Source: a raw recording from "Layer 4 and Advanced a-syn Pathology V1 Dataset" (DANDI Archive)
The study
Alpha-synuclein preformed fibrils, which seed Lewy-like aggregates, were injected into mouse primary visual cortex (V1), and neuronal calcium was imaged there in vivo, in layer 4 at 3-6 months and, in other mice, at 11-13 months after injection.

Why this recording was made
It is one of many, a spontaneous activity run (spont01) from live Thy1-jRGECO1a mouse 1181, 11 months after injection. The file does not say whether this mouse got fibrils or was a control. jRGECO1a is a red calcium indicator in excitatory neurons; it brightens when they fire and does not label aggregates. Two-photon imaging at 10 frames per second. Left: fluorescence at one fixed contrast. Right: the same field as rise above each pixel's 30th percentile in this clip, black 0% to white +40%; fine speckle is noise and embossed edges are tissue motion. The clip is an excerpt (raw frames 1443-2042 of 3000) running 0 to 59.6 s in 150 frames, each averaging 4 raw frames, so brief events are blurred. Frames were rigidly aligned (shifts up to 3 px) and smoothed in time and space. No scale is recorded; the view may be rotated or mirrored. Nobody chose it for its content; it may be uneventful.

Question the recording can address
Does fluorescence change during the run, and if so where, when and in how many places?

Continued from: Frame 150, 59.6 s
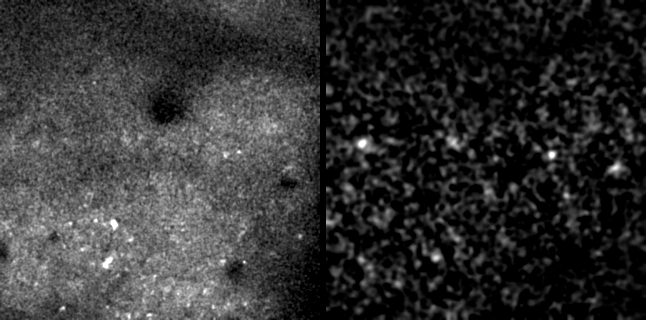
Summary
Excitatory neurons in this visual cortex carry jRGECO1a, which brightens when spikes admit calcium and dims as pumps and exchangers clear it. Most of the signal comes from neuropil, the felt of dendrites and axons, so a broad rise probably reports loosely synchronous input to many processes. The neuropil began near rest, then rose and fell repeatedly. The clearest rises, 5-15% above baseline, peaked near 9.4 (with a second peak at 11.2), 24.0, 27.6, 30.8, 38.0, 47.2, 49.6 and 58.4 s; smaller ones came near 4.4, 15.2, 17.6, 42.8 and 56.0 s. The burst at 23.6-24.0 s was the largest and most abrupt and took over a second to fade. Quiet periods fell between them, deepest after the start near 22.8, 44.8 and 52.4 s. Different parts of the field led different rises. Small puncta, probably bits of neurite, brightened at separate sites, mostly for 0.4-1.6 s, some with the neuropil (24.0, 28.0, 38.0 s) and some apart from it. No cell body clearly fired.

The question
Answered for fluorescence, partly for firing. Fluorescence clearly changes, in about nine broad neuropil peaks plus weaker ones at the times above, involving essentially the whole field, including the large vessel's shadow, where the map understates it. About two dozen separate small sites brighten well above noise at least once, in the bright cluster, beside vessels and near the field edges; brief dimming of the same size is almost absent. That count is a minimum, because fainter events are lost in noise. The best case for firing is 23.6-25.2 s: mean fluorescence jumps by 10% of baseline in 0.4 s while steady puncta hold, and a small two-spot process rises and decays with it. The movie cannot prove that every punctum fires rather than enters focus. It cannot address alpha-synuclein's effect.

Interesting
First, focus and neuropil come apart. The steady puncta dimmed together, by about a fifth at 20.0-20.4 s and a quarter at 35.2 s, with little neuropil change, and they held their brightness through the large rises and falls. Vessel sharpness did not track low neuropil either. Depth movement is therefore an unlikely cause of the waves, though it may create some puncta. I am fairly sure of this. A calcium-insensitive second fluorophore, with pupil and locomotion recording, would test it and show whether arousal drives the waves.

Second, the neuropil fluctuates without any clearly active cell body. The plane may hold few labelled somata and mainly report axons and dendrites from elsewhere. In these mouse lines jRGECO1a falls to half within about 0.2 s [PMC6181368], so four-frame averaging may also hide brief somatic events. I am moderately sure that somatic activity is sparse here. A depth stack and the unaveraged frames would test it. The 23.6 s jump was also about three times steeper than any in two other spontaneous clips, one from this mouse, which is too few to say whether such bursts are unusual.

Third, a few cluster puncta stay bright throughout, even at 44.8 s. Lysosomal jRGECO1a, marked by LAMP-1 in mouse visual cortex [PMC4846379] and also seen in the Thy1 lines [PMC6181368], is the likeliest source; age-related lipofuscin is another guess. Spectral or lifetime imaging, then LAMP1 and phospho-synuclein staining of the same site, could identify them.

